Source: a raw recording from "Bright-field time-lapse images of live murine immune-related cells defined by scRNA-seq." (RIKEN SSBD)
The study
The depositors filmed single live mouse cells, then isolated each with an automated cell picker and profiled it by single-cell RNA sequencing, which gave its type. One set covers three cell lines (T cell, leukemia, hematopoietic progenitor); the other covers primary blood CD4+ T, CD8+ T and B cells.

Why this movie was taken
It is one of many recordings pairing a cell's appearance over time with its sequencing-defined type, and was not chosen for a particular event. The target cell was assigned to the T cell line; the three lines were probably imaged as a mixture (inferred from the file name). Any other cell in view is of unknown type. No treatment or control is recorded; medium, temperature and substrate are unknown. Imaging is greyscale bright field, Nikon Ti2-E, 20x, one focal plane, with no reporter; brightness is optical contrast and depends on focus. There are 30 frames, 1 min apart, 0 to 29 min. The 32 x 32 µm crop was enlarged 4x (0.08 µm per pixel as shown; original 0.32), with fixed contrast and no frames dropped or averaged. The crop appears re-centred on the cell each frame (inferred), so travel across the dish cannot be read, and neighbours or debris may shift because the crop moves.

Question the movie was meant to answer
What do the shape, outline and internal optical texture of this cell look like over 29 min, and do they or its relation to anything nearby change?

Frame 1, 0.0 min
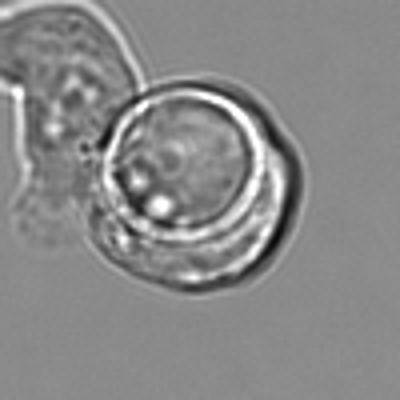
The recording follows live mouse cells, with a target that sequencing assigned to a T cell line. Such lymphoid cells typically have a large nucleus, little cytoplasm and a cortex of actin and myosin under the membrane. Cortical tension keeps them round, and local actin assembly pushes out protrusions when they crawl or press against a neighbour. With no reporter, contrast comes from refractive index and focus, so the movie can test whether shape, texture and contacts stay stable over 29 min, but not which molecules act.

At the start, a smooth, taut, round body about 11 µm wide sits off-centre within a crescent of granular material, the whole spanning roughly 17 µm. The round body has an intact-looking edge and fairly even contents, with refractile granules, perhaps lipid droplets or vesicles, gathered on one side. It could be a very large nucleus, a large vacuole pushing the cytoplasm aside, or a cell enclosed by or lying above or below a second one. One focal plane cannot separate these, so which part is the sequenced T cell remains open. A flatter, spread neighbour of unknown type, with internal vesicles, a crisp margin on its main body and a thin, faint trailing end, abuts the pair, so contact already exists; adhesion is unproven.

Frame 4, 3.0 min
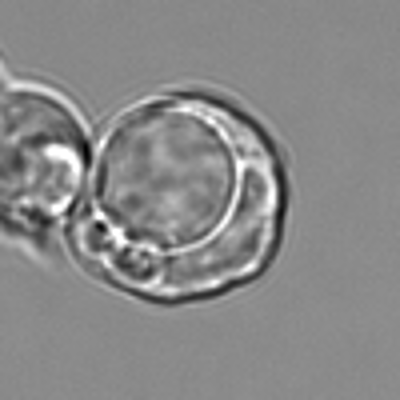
The neighbour pulls in its extended body within about two minutes: it narrows at a neck, and its faint trailing part shrinks by 2 min to a small knob beside a rounder cell body. By 3 min the knob is no longer distinct, and a strongly refractile crescent, probably folded membrane or crowded granules, stands against the contact. This would fit actomyosin contraction retracting a tail, though part of the cell may have left the focal plane or the crop. It stays in contact, but the contact shifts along the pair's flank, so the cells are moving relative to each other.

The inner body keeps its size, about 11 µm, while the surrounding crescent extends farther around it and its margin becomes angular, probably through local cortical remodelling. Vesicles now resolve in the crescent, pressed against the inner rim, so the granules I placed inside the round body may partly have lain above or below it; a focus change could contribute. The crescent also holds a smooth, sharply outlined pocket that could be a nucleus pushed aside. The body's mottled look does not decide its identity, because cytoplasm above or below a vacuole would look mottled too. A nucleus, a vacuole and an enclosed cell all remain possible.

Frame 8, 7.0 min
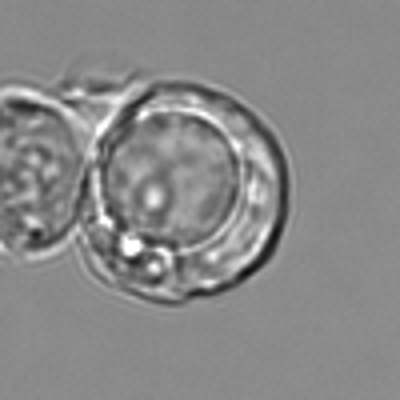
The neighbour is still remodelling its cortex, so the retraction I described at 3 min was one phase of a continuing cycle rather than a lasting withdrawal. It spreads a faint sheet from one end at 4 min and another from the opposite end at 5, elongates into a spindle along the pair's flank by 6, then becomes rounder again within a minute. A thin process now bridges the cleft to the pair's adjacent shoulder. It probably belongs to the neighbour, which had a blunt protrusion on that side at 6 min. Actin-driven extension alternating with contraction would fit this pace. Contact persists throughout, but the pair is not visibly deformed, and nothing shows adhesion or signalling.

The inner body stays round and about 11 µm wide, while the surrounding cytoplasm now forms a more even rim and the outer margin loses its corners. A body held inside one cell, whether nucleus, vacuole or engulfed cell, suits this better than two cells side by side. The surrounding cytoplasm appears optically denser than both the medium and the inner body. Nuclei are usually less dense than their cytoplasm (PMC12356907), and so is a fluid vacuole, so this leans mildly against an enclosed cell. The vesicle cluster stays beside the inner rim but rearranges. The refractile spot over the inner body appears only at 7 min, so its depth is unknown.

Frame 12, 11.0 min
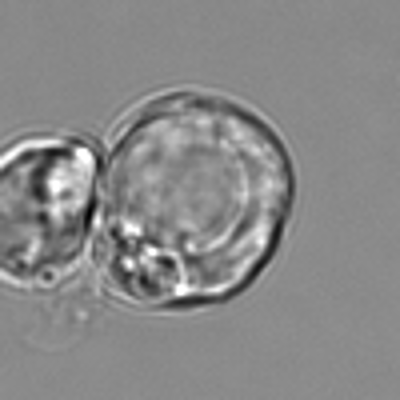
The neighbour keeps remodelling its cortex. The thin process across the pair's shoulder shortens by 8 min and is gone by 9, so that bridge was transient. At 10 min a strongly refractile ridge appears near the contact and broadens by 11, as the cell becomes more angular and a faint sheet spreads from its opposite end. The ridge is probably a membrane fold or thickened cortex, and the sheet a thin actin-driven protrusion or a bleb. Contact persists along a fairly straight face, without evidence of signalling or transfer.

Within the larger unit, the inner boundary loses sharpness from 9 min, leaving mainly an arc on the side away from the neighbour, while the outer margin stays crisp. The inner body has probably tilted or shifted in depth; breakdown is not shown. An enclosed cell and a nucleus both remain possible. Beside it, a rounded, vacuole-like compartment about 3 µm wide is clear at 9 to 10 min, then looks mottled, suggesting crowded vesicles rearranging.

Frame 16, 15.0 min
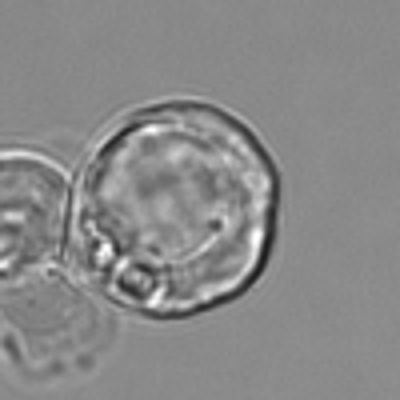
The neighbour pushes out, withdraws and re-forms a thin lobe beside the contact. The sheet seen at 11 min reaches about 8 µm by 12, shrinks to a small bulge at 13, then re-expands by 15 as a wider lobe with granules near its rim. Such speed fits pressure-driven blebbing or actin-driven spreading followed by cortical contraction. The granules suggest that cytoplasm enters it, though an out-of-focus cell beneath is possible. The refractile ridge rounds up at 12 and is gone by 13, so it was a transient fold. Contact holds along a straight face, with no sign of transfer.

In the larger unit, the inner boundary stays weak and incomplete from 12 to 15 min, traceable over little more than half of its course, with the clearest stretches being arcs at opposite ends of the body at 14 and 15. Its size cannot be read reliably here. The crisp outer margin and unmixed contents speak for a tilt or depth shift rather than breakdown, which is not shown. The outer margin becomes faceted at 13, then partly smooths, consistent with mild cortical remodelling. The roughly 3 µm compartment is ring-like again throughout, so its mottling at 11 min probably reflected overlapping vesicles or focus rather than loss.

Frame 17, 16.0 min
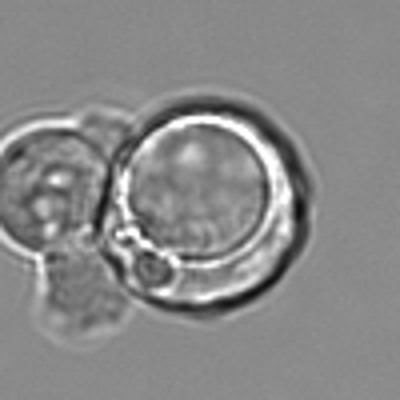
The neighbour reshapes again while the larger unit keeps its architecture. Its spread lobe draws in to a blunt, stubby protrusion about 7 µm across, and a smaller lobe about 3 µm wide appears at the opposite end of the contact. Both seem to open into the cell body where its refractile rim is interrupted, which makes a separate cell beneath less likely. Cortical contraction driving cytoplasm into weakly supported cortex could produce this, though actin-driven spreading is also possible. The neighbour also shifts about 2 µm along the pair's flank without losing contact.

The inner body now has a complete, smooth boundary at its former 11 µm width, further evidence against breakdown; a focus change probably accounts for much of the sudden contrast and the loss of the dark spot. The edge is slightly flattened beside the vesicles and the persistent 3 µm compartment. A nucleus flattened beside a centrosome–Golgi region could look like this, but so could an enclosed cell.

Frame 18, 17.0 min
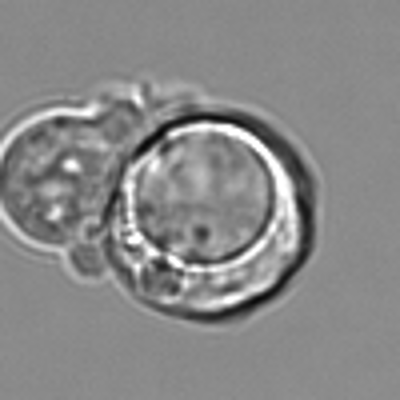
The neighbour switches its main protrusion from one end of the contact to the other. Its stubby lobe shrinks from about 7 to 3 µm across within a minute, while the small opposite lobe broadens and sends a thin, folded sheet over the larger unit's shoulder, spanning about 9 µm in all. Retraction and extension fall within the same interval, which would fit cortical contraction driving cytoplasm toward weaker cortex, with actin assembly probably spreading the thin sheet; their order cannot be resolved. The sheet reaches the shoulder bridged at 7 min, so the neighbour revisits this surface, but adhesion is unproven.

The inner body stays about 11 µm wide with a largely continuous boundary, but its edge is straighter toward the neighbour, where the surrounding rim is thinnest. Gentle pressure or a tilt could cause this. A dark spot is visible over the body again, but about 4 µm from the one seen at 15 min, so it need not be the same granule. The 3 µm compartment looks mottled again, as at 11 min, so its ring-like appearance is intermittent and its contents may be shifting.

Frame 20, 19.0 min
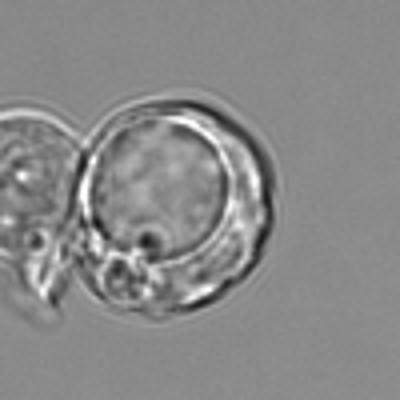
The neighbour switches its main protrusion back again, so activity alternates between the two ends of the contact every few minutes. At 18 min its shoulder lobe is thicker and rounder, about 5 µm wide with a thin sheet ahead. The opposite lobe has gone, leaving short, thin processes that could be retraction fibres or folds of a sheet seen edge-on. By 19 min the shoulder lobe has been withdrawn into a smooth margin, and a folded, refractile protrusion about 6 µm long extends from the other end. Shifting cortical contraction and actin assembly would fit, but nothing identifies the trigger. Contact persists.

In the larger unit, the inner body stays about 11 µm wide, and its edge toward the neighbour is curved again, so the flattening at 17 min was transient. The dark spots over it number one, two, then one at its rim beside the vesicles. Such rapid change suggests granules above or below it, moving or passing through focus, rather than nucleoli. The outer margin becomes finely scalloped away from the contact, suggesting mild cortical ruffling.

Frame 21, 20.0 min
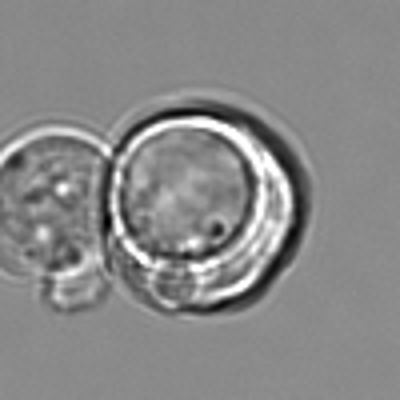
The neighbour rapidly contracts the folded protrusion that it extended at 19 min, leaving a blunt lobe about 5 µm wide and 3 µm long at the same end of the contact. The thin outer sheet is no longer visible, and the lobe's edge is now compact and rounded. Cortical contraction drawing in a thin sheet or bleb would fit, with no switch to the opposite end this time. The cell bodies stay in contact along a straight face.

The inner body keeps its size of about 11 µm and its mottled texture. Its much stronger rim resembles the 16 min appearance and is probably largely a focus change, which may also contribute to the smoothing of the scalloped outer margin. The dark spot lies almost 4 µm farther along the inner edge, while the 3 µm compartment shifts only about 1 µm in the same direction. If it is the same granule, rigid rotation alone cannot explain this; independent movement, tilt or another granule entering focus could. A nucleus, a vacuole and an enclosed cell all remain possible.

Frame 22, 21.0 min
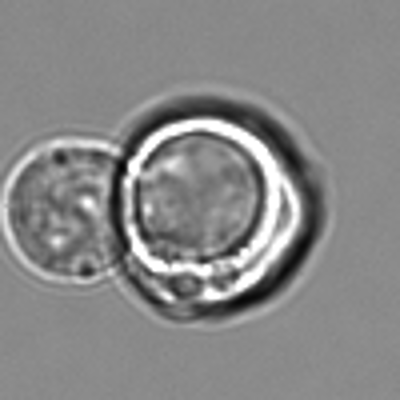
The neighbour rounds up: its blunt lobe is gone, no protrusion is visible at either end of the contact, and its free margin becomes a smooth arc on a body about 11 µm across. Cortical tension drawing the lobe back into the body would fit, making this a pause in the alternating protrusions, though one frame cannot show whether it lasts. The contact is now curved, with the larger unit bulging into the neighbour's outline. The neighbour may be indented or may lie partly above or below it; stronger adhesion is not shown.

The inner body keeps its size, while the surrounding cytoplasm narrows on the far side and its margin draws into a blunt corner, probably mild cortical remodelling. The 3 µm compartment now looks smaller and darker beside a second mottled vesicle, and the dark spot is no longer visible. The inner rim is also much stronger, so a focus shift could explain these changes without vesicle shrinkage or loss.

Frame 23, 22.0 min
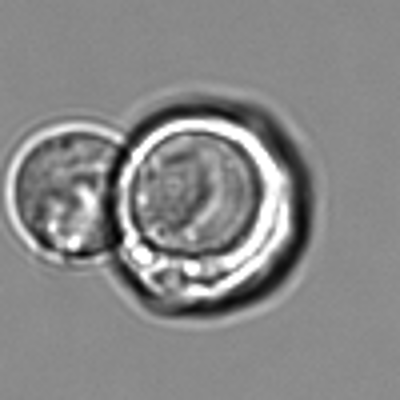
The neighbour holds its rounded state for a second minute, with no protrusion at either end of the contact and a body still about 11 µm across, so the pause is more than a single-frame reading. Sustained cortical tension with little protrusive assembly would fit. It is not inert: it sits about 1 µm farther along the larger unit's flank, and its refractile granules gather on one side, though focus could affect their contrast.

A curved ridge now crosses the inner body, bulging away from the neighbour and bounding a finely textured region about 6 to 7 µm wide. It could be a fold in the inner body's surface, a nuclear edge inside an enclosed cell, or the front of a thin sheet from the neighbour lying over it; one frame cannot decide. The inner body's outline stays smooth, so there is no sign of division or rupture. The surrounding cytoplasm's blunt corner recedes, consistent with mild cortical relaxation. Refractile granules about 1 µm wide stand out beside the 3 µm compartment, whose border is less distinct, probably through vesicle movement or focus.

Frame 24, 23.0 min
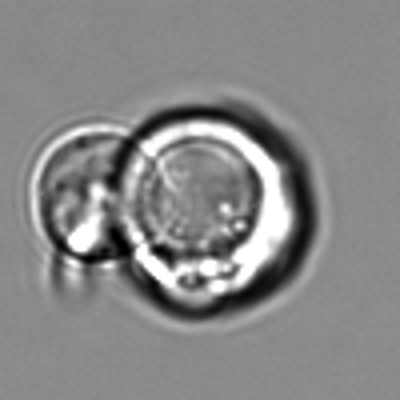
The neighbour ends its two-minute pause and slides about 2 µm closer to the larger unit, so that the two bodies now clearly overlap. Its free margin stays round, about 11 µm across, while less of its body remains outside the pair's outline. Short, streaked processes about 2 µm long appear at its end beside the contact, resembling a ruffled sheet or fine folds. A stronger refractile band inside it probably reflects crowded granules or a membrane fold.

The pair's refractile rim weakens at the contact, and a fine line runs from the neighbour's shoulder onto the inner body. This line follows the continuation of the neighbour's own round margin, which fits the edge of its body seen through the larger unit and lying roughly 3 µm inside the inner body's outline. The broad ridge seen at 22 min, farther across the body, is gone; it may have been a thin sheet reaching ahead of the neighbour, or a surface fold. The neighbour's rim is sharp while the larger unit's is broad, so the cells lie at different depths. Such overlap is not engulfment or transfer.

The vesicle cluster and compartment shift together by 1 to 2 µm along the inner rim, more than the outer margin, consistent with a small rotation or cytoplasmic flow. New refractile spots over the inner body, on the side away from the neighbour, are probably granules at another depth.

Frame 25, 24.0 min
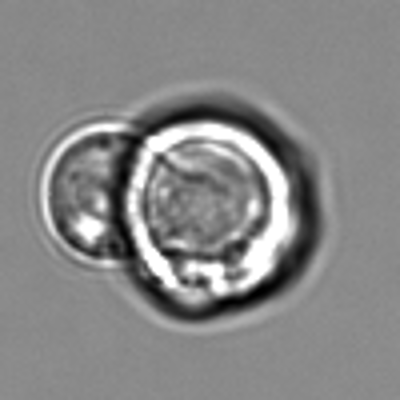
The neighbour withdraws or folds away the short processes seen at 23 min and regains a smooth, rounded margin. Cortical tension drawing in small ruffles would fit. It holds the deeper position it reached a minute ago, with the distance between the two bodies almost unchanged, so the overlap is maintained rather than increased, without evidence of engulfment. Its refractile band breaks up into a compact granule cluster, though depth may contribute.

A curved groove about 6 to 7 µm long now crosses the inner body. It starts at a notch where the neighbour's round margin, continued across the pair's strong rim, meets the inner body's edge, but it runs farther across than that margin would. This favours a thin sheet reaching out from the neighbour's shoulder across the larger unit, although a fold in the inner body's surface is not excluded. The line is sharp while the larger unit's own rim is blurred, so it lies nearer the neighbour's depth than the larger unit's edge. The inner body's outline and size are otherwise stable, so division is not shown. The spots over it are reduced to mainly one near its edge, probably through movement or focus.

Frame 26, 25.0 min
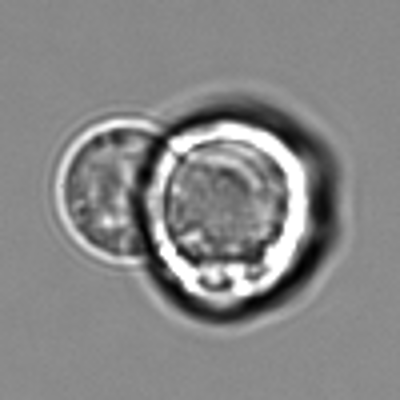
The neighbour probably spreads or refolds a thin sheet across the larger unit within a minute: the single sagging groove seen at 24 min is replaced by two or three nested arcs that bow toward the far rim. They begin at the same small notch, which again lies where the neighbour's round margin crosses the inner body's edge, and they reach about 5 µm beyond that margin, as if one end is held while the rest shifts outward. Such rapid change argues against a fixed nuclear cleft. The shared origin favours a sheet from the neighbour over a fold in the inner body's own surface, without proving it, and some arcs could be optical fringes.

The vesicles keep nearly the same position along the rim, so whole-unit rotation is an unlikely cause. The 3 µm compartment is again clearer, with a bright centre and dark border, while the inner body's edge beside it looks flatter, perhaps through local pressure or tilt.

The neighbour's body stays rounded, about 11 µm across, without a clear protrusion on its free side or further overlap. Its compact granule cluster becomes fainter and more dispersed, through movement or focus.

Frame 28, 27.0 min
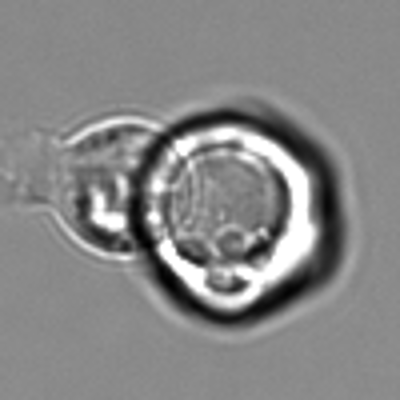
The neighbour breaks its rounded pause by polarising away from the larger unit. A small ruffled process emerges from its free side at 26 min, then by 27 min becomes a thin sheet about 5 µm wide and at least 4 µm long, leaving the crop. The refractile rim opens where it emerges, while granules or folded membrane gather into a strongly refractile mass nearer the contact. Actin-driven spreading would fit such a flat sheet. Its body also backs out by almost 1 µm, which might be the start of crawling away, but the cells remain overlapped.

Over the inner body, the arcs flatten into diagonal lines at 26 min, and at 27 the main line falls on the continuation of the neighbour's round margin. The front on this side has thus drawn back from several micrometres ahead of the body to the body's own edge while a new one opens on the opposite side. This fits a neighbour that reverses its polarity by withdrawing one sheet and spreading another, though a fold in the inner body's surface cannot be excluded for the earlier arcs.

The larger unit's outer margin becomes more angular, and a round vesicle about 2 µm wide resolves near the compartment, through movement or focus.

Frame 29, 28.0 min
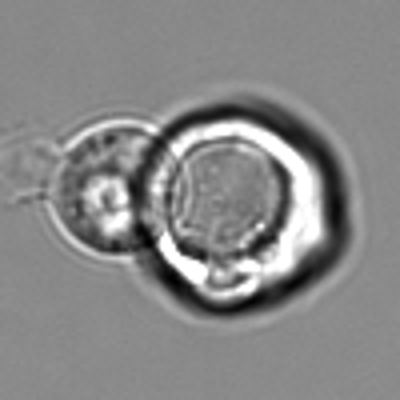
The neighbour keeps its protrusion on the side away from the larger unit for a second minute. The sheet stays about 5 µm wide and still leaves the crop, but it looks smoother and its lower edge is a fine line that could be a fold. The cell body behind it is rounder, and the refractile mass has become a ring about 3 to 4 µm across with a dark centre, probably granules regrouping around a vesicle, though depth could do the same. Sustained actin-driven spreading would fit. The body backs out slightly again, by about 0.4 µm, but contact persists, so departure is not shown.

Over the inner body, the lines shrink to a narrow lens about 1 to 1.5 µm wide along the neighbour's side. The lens's outer edge continues the circle of the neighbour's free margin, so it is best read as the neighbour's own body overlapping the larger unit, with little or no sheet left ahead of it. That leaves the sheet on its free side as its only clear protrusion.

The round vesicle that resolved at 27 min is no longer distinct, probably through movement or focus, while the compartment beside it remains. The surrounding cytoplasm widens into the outer corner farthest from the contact, consistent with mild cortical remodelling.

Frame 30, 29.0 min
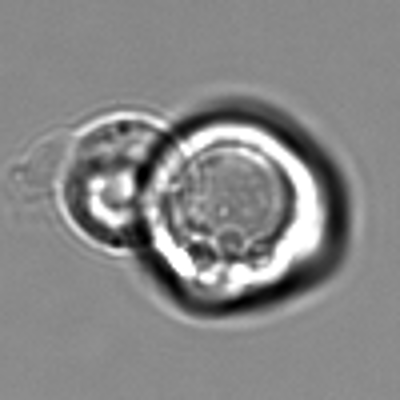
The neighbour does not crawl away. Its rounded body settles slightly back toward the larger unit, by no more than about 0.5 µm, and its thin sheet, drawn in farther than that, now ends inside the crop as a tapered lobe about 4 µm long with a small granule near its tip. Retraction of the sheet therefore outweighs movement of the whole cell. Its refractile ring opens into a crescent around a paler centre, consistent with granules shifting around a vesicle.

A broader mottled strip replaces the lens along the neighbour's side, and its edge still follows the neighbour's round margin, so the overlap persists at roughly 2 µm across the inner body and is not shown to be engulfment. The neighbour's rim stays sharp while the larger unit's is broad and reversed in contrast, which puts the two cells at different heights. On an inverted microscope this order suggests that the neighbour lies lower, probably partly beneath.

Several rounded vesicles about 2 µm wide now scallop the inner body's edge, and the 3 µm compartment is no longer distinct. Vesicle movement, rotation or focus could explain this. The inner body is otherwise intact at roughly 10 µm; whether it is a nucleus, a vacuole or an enclosed cell, and which part was sequenced, remain unresolved.

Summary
Lymphoid cells balance cortical tension, which rounds them, against local actin assembly or pressure, which pushes out protrusions. Both cells here show such remodelling, but the neighbour is far more active. It drew in an extended body by 3 min, formed and lost a thin bridge to the larger unit's shoulder (7 to 9 min), then remodelled lobes beside the contact, switching ends between 16 and 19 min. It rounded up from 21 min, slid about 2 µm closer between 22 and 23 min so that the cells overlapped in depth, and probably spread a thin sheet across the larger unit until 26 min. At 26 to 28 min it backed out by about 1 µm and sent a sheet the other way, partly drawn in by 29. Contact persisted throughout.

The larger unit stayed about 17 µm across, its margin alternating between smooth and angular. Its round inner body stayed 10 to 11 µm wide beside shifting vesicles, though its boundary was too weak to measure from 9 to 15 min. Neither division nor rupture was seen. Contraction and actin assembly are inferred, since no molecules were labelled.

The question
Partly answered. If the larger unit is the target, its architecture persists: a round inner body within granular cytoplasm from start to end. Its outline changes mildly, becoming angular by 29 min, while its vesicles rearrange and its texture varies, partly through focus. Its relation to the neighbour changes clearly: a flank contact becomes a straight face (13 to 20 min), then an overlap that reaches about 3 µm across the inner body at 23 to 26 min and eases to about 2 µm by 28, without demonstrated adhesion, engulfment or transfer. The movie cannot show whether the inner body is a nucleus, a vacuole or an enclosed cell, or which part was sequenced; the T cell line label settles neither point.

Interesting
1. The inner body keeps its outline while vesicles cluster beside it and dark granules move over it by up to 4 µm in a minute. Its edge contrast suggests that it is less dense than the surrounding cytoplasm, as nuclei usually are (PMC12356907) and as a fluid vacuole would be. Another T-line cell in the set carries a sharply bounded, vacuole-like compartment 4 to 5 µm wide, while nuclei in the comparison cells show only faint edges, so a vacuole deserves weight. An enclosed cell remains possible; entotic hosts have a crescent-shaped nucleus (PMC10907354), and a smooth pocket in the crescent early on could be one. Three-dimensional imaging with DNA and membrane dyes would decide.

2. The neighbour's main protrusion switches ends of the contact within a minute (16 to 19 min), then the cell rounds up. Competing cortical sites could share a limited contractile or actin supply. I am fairly confident of the switching, but not of the mechanism. Lowering Arp2/3 in primary T cells replaces lamellipodia with blebs (PMC7028084), so faster imaging with actin and myosin reporters plus inhibitors of myosin or Arp2/3 would separate blebbing from sheet growth.

3. From 21 min the larger unit's optical rim broadens while the neighbour's stays equally sharp, so focus drift alone is an unlikely cause. Lines over the inner body at 23, 27 and 28 min continue the neighbour's round margin, which makes overlap likely. The rim contrast suggests the neighbour lies lower, perhaps wedging beneath and lifting the larger unit. Z-stacks would test this; separation after gentle flow would test adhesion.

